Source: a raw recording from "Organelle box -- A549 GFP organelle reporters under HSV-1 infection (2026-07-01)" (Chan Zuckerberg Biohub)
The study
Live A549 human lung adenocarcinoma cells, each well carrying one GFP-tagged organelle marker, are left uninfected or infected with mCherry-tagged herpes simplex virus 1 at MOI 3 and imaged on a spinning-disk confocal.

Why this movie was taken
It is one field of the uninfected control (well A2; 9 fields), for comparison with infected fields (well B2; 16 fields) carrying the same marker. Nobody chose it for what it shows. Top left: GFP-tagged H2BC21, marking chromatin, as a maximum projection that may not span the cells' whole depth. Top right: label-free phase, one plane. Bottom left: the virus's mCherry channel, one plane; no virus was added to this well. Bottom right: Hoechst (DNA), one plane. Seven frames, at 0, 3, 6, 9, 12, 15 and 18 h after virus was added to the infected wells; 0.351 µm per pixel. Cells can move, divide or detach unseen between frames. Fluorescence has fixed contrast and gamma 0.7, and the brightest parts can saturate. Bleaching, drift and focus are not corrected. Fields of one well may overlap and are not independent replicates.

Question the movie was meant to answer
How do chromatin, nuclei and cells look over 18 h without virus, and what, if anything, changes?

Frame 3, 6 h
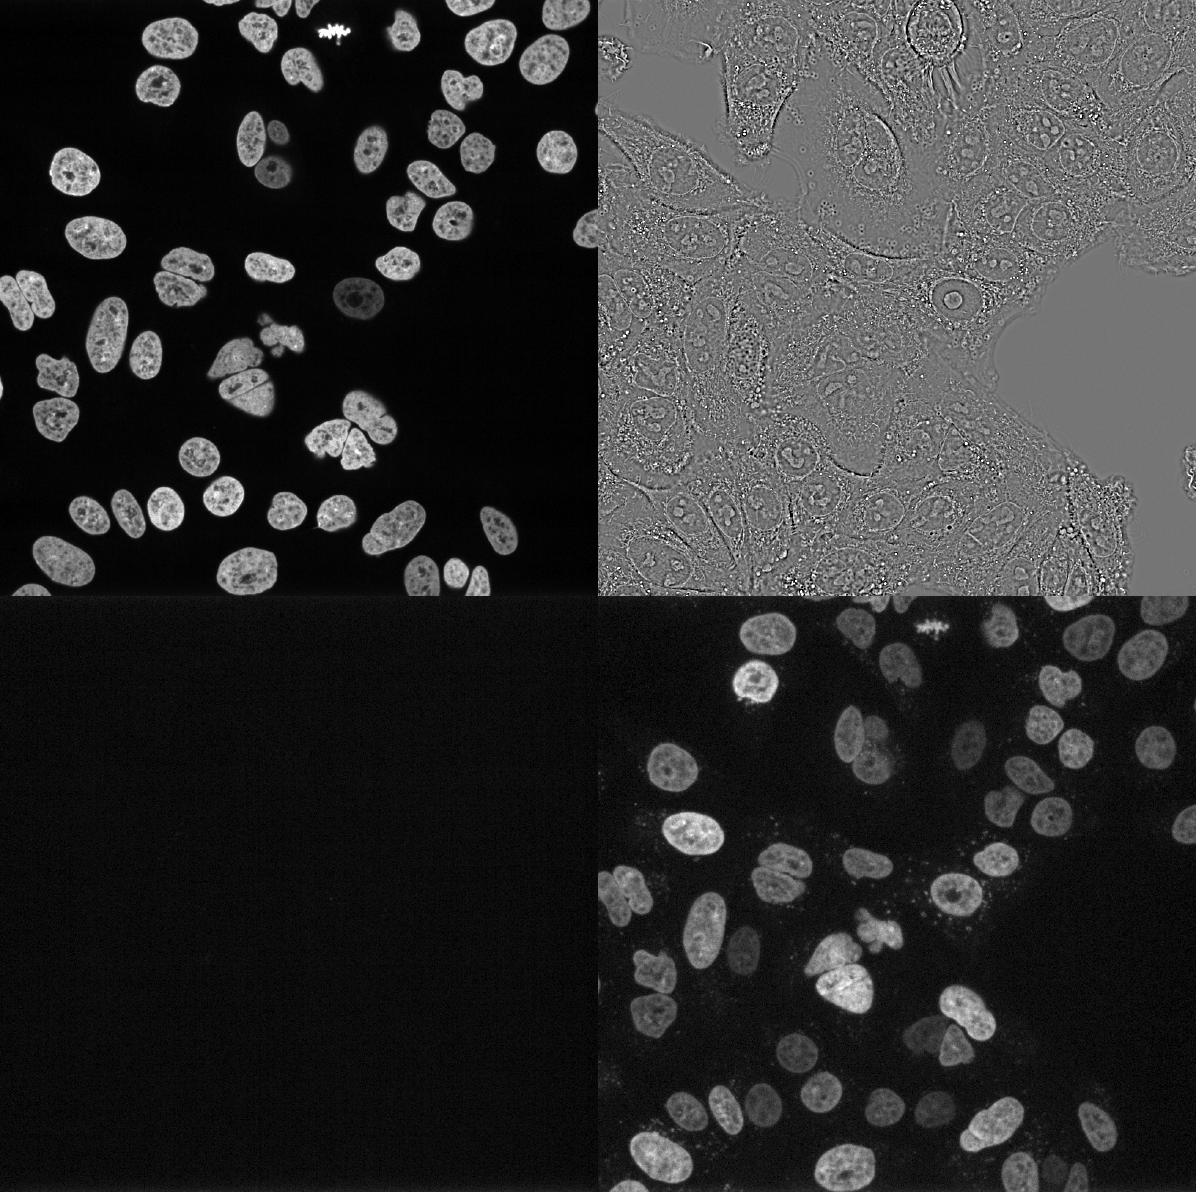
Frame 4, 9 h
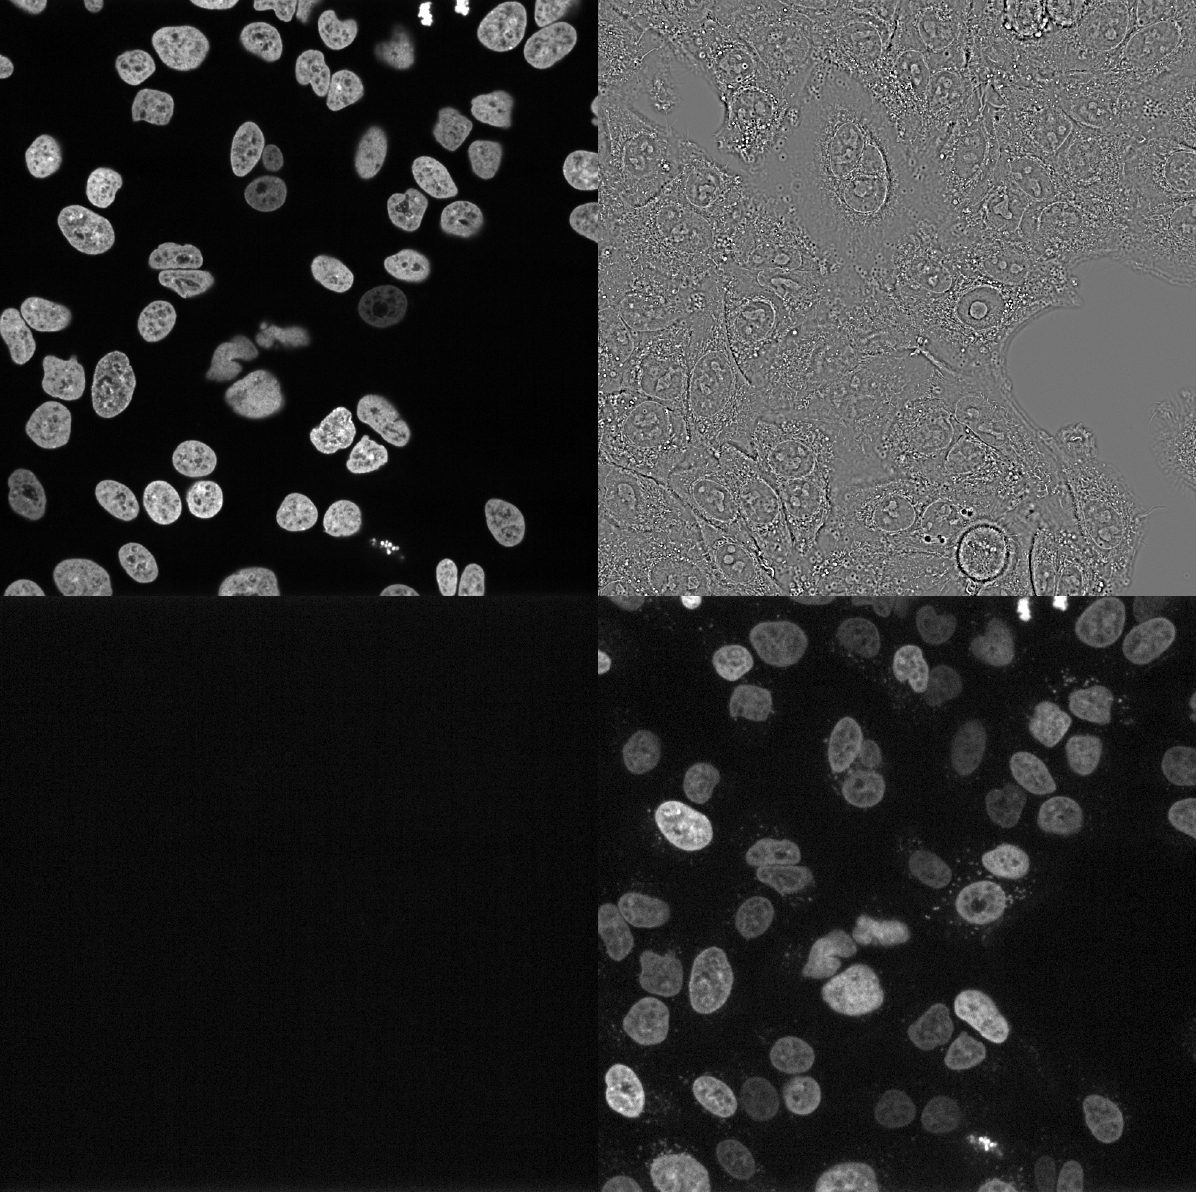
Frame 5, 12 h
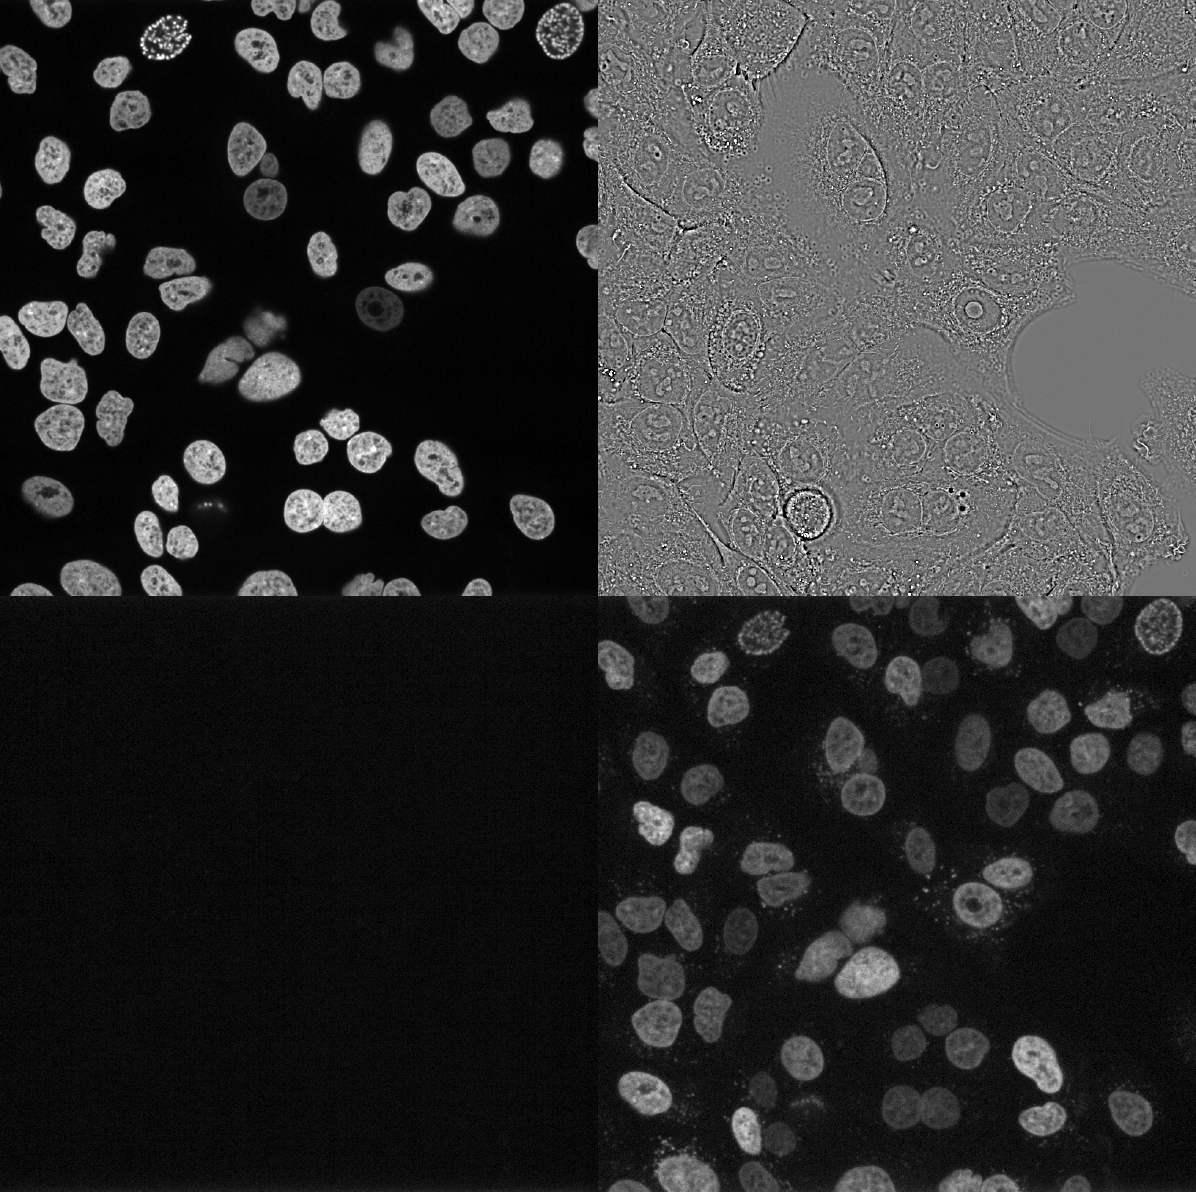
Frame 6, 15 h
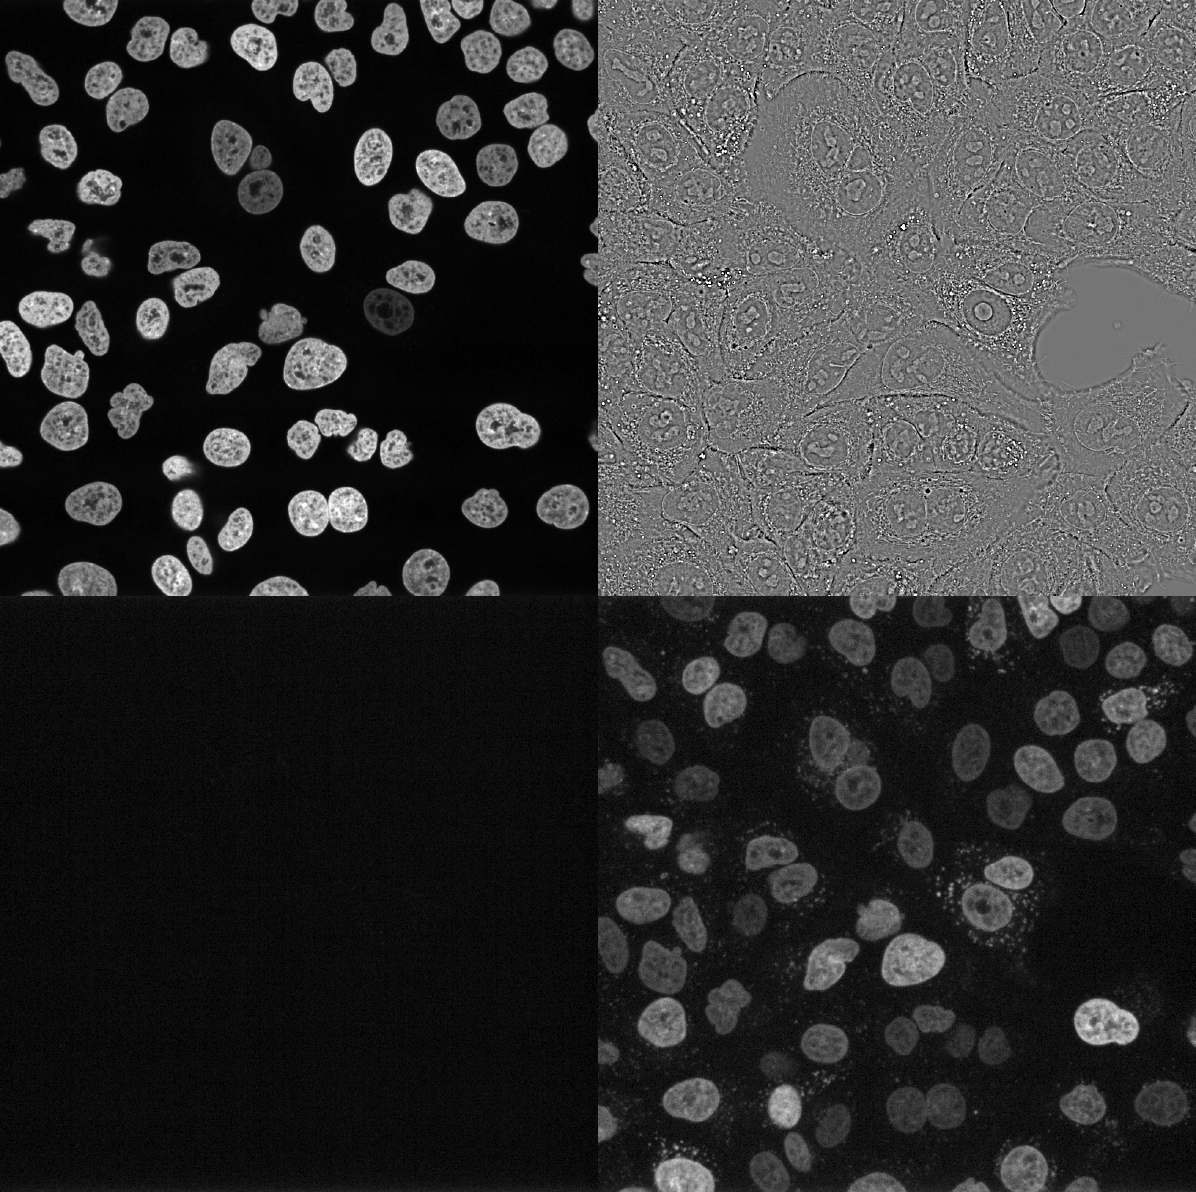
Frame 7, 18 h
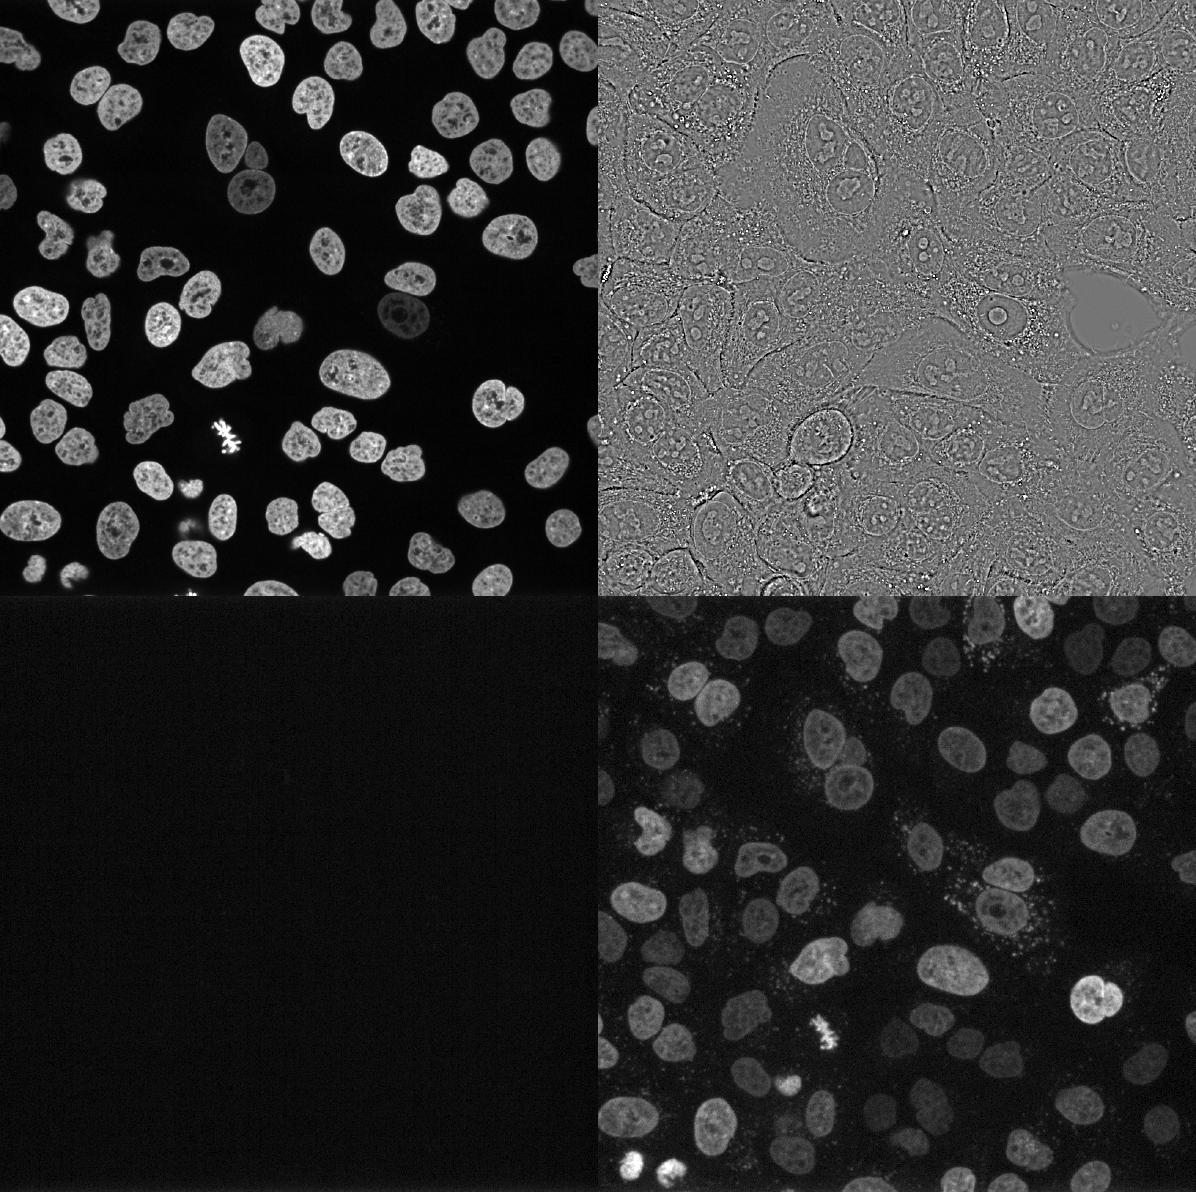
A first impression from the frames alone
Unequal H2B levels in nuclei of one apparent cytoplasm become more alike. Frames: the oval nucleus is clearly brighter in H2B than its round neighbour and the small third nucleus. The measured gap between the larger two narrows from about twofold at 6-9 h to about 1.5-fold at 18 h, mainly because the oval nucleus dims, while Hoechst differs only about 1.3-fold. Known: nuclei sharing cytoplasm draw on the same new histone pool. Inference: this could be a recent heterokaryon, formed by fusion of a high and a low expresser, whose chromatin is slowly equalising. Sisters left by failed cytokinesis should start more alike. Two overlapping cells, focus change or bleaching remain possible.

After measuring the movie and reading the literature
Three grouped nuclei become more alike in H2B
In one uninfected cell that seems to hold three nuclei, one nucleus starts about twice as bright in tagged histone as the other two and the gap shrinks over the last 9 to 12 hours, but 22 of 74 unrelated pairs of nuclei drifted together by as much, so histone sharing or a recent cell fusion is not shown.

What would decide this, a membrane label and tracing of histone from one nucleus, is not in the data. The test that could be run, comparison with unrelated nuclei, does not clearly set this cell apart.

In the upper part of this uninfected field one broad, flat cell carries three nuclei: a bright oval, a dim round and a dim small one. They travel together in all seven frames within one granular perinuclear zone, and phase shows no cell border between them. One shared cytoplasm is likely but inferred.

The H2B difference is real. With display gamma undone, the oval is about twice as bright as the round nucleus at 6-9 h, without saturation. By 18 h the ratio is 1.60 in eroded cores, 1.58 by upper quartile and 1.84 by central-disk mean; integrated signal goes from 2.81- to 1.66-fold. Hoechst stays at 1.07-1.28 without trend. The oval also approaches the small nucleus. But the ratio does not fall consistently before 6 h, and by disk mean it ends no lower than it began.

In concentration the oval dims most (to 0.52; round to 0.70). In integrated projected signal the round nucleus gains (1.35) while the oval loses (0.80), and the round enlarges most of 40 tracked nuclei. Bleaching cannot change a ratio, but growth, flattening and a projection that misses part of the depth can.

Among unrelated same-field pairs starting at least 1.5-fold apart, 22 of 74 narrowed as much, 10 of 74 monotonically, and 9 of 74 in both core and integrated signal. Pairs share nuclei and are not independent; eight tracks checked by eye were sound. On the other side, only 1 of 11 close-neighbour pairs narrowed as much, one kept a nearly six-fold gap, and the oval's fall is the largest of 40. The convergence is suggestive, not distinctive.

No second case was seen by eye in three other uninfected fields; two infected fields cannot test it.

Histone passage between nuclei of one cytoplasm is known for linker histones in Aspergillus and, as cited there, fused HeLa cells (PMC6095493), and H2B-eGFP exchanges within human nuclei over hours (PMC3049323). Sharing is plausible, about 35%. A recent fusion of a high and a low expresser is unobserved, about 10%; faulty division is at least as likely an origin. The record has no paper. The safe statement: one apparently trinucleate cell shows unequal H2B that narrows late, by an amount some unrelated nuclei also show.

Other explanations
1. Shared cytoplasm slowly equalises H2B, by exchange or common new supply, whatever the nuclei's origin: about 35%. For: both dim nuclei approach the bright one; the round gains integrated signal while the oval loses; few close unrelated pairs do the same (1 of 11); H2B-eGFP exchanges within a nucleus over hours (37% recovery at 90 min, PMC3049323). Against: one cell; late onset; 22 of 74 unrelated pairs match; growth of the round nucleus could raise its signal without transfer.
2. Recent heterokaryon of a high and a low expresser (a subset of 1): about 10%. For: twofold gap; dim cells exist in the well. Against: no fusion seen, nuclei together at 0 h, no mark of two parents.
3. Failed or multipolar division with unequal genomes or import, as the origin of the nuclei: at least as likely as fusion. The small third nucleus fits; Hoechst is one plane, so DNA content is unmeasured. It can combine with 1 or with ordinary drift.
4. Two overlapping cells: about 10%; against it, one perinuclear zone and joint movement.
5. Imaging: bleaching is common to all nuclei, and none saturates. GFP is a maximum projection that may not span the cell, so flattening of the oval or an incomplete stack could change its projected brightness; this can produce part of the narrowing and is not excluded. Disk sharpness rose modestly in both large nuclei but fell in the small one, 0.133 to 0.096, so oval/small is the less secure comparison.

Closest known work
Nearest: PMC6095493 (opened, passages read): histone H1 passes between nuclei sharing a compartment in Aspergillus, including heterokaryons; its introduction cites pulse-chase work in which linker histones moved from human to avian nuclei in fused HeLa cells independently of new synthesis. Same: histone movement between nuclei of one cytoplasm. Differs: linker histone, fungus or forced fusion, transfer proved by photoactivation or two colours.
PMC3049323 (opened, passages read): H2B-eGFP FRAP in HeLa, 37% recovery at 90 min; it cites Kimura and Cook 2001 (not opened; not found by search). Same: H2B turnover in living human cells. Differs: within one nucleus.
PMC12724232 (opened, passages read): H2A-H2B exchanges faster than H3-H4; short FRAP in equine cells.
PMC2669054 (search abstract only): multinucleate tumour cells by acytokinetic division or fusion.
What is left as new: only a single example of H2B levels converging over hours in a spontaneous trinucleate A549 cell, with no proof of transfer. No paper plotting this was found in ten searches.

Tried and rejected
Automatic segmentation merged oval and small in frame 2 and gave no separate small nucleus in frame 5, so the frame 2 and 5 oval sums were not relied on. Seeded segmentation misplaced the small/round boundary in frame 7, so its frame 7 sums were not used. Central disks sample nucleoli, so the upper quartile was added. The first tracks were filtered; a sample of eight was checked by eye. The neighbour-only null is small (11 pairs; 4 with stricter tracks; none with the strictest) and was not used alone. The dim/bright pair in A_2_3 was considered as a second shared-cytoplasm case but cannot be told from two adjacent or overlapping cells.

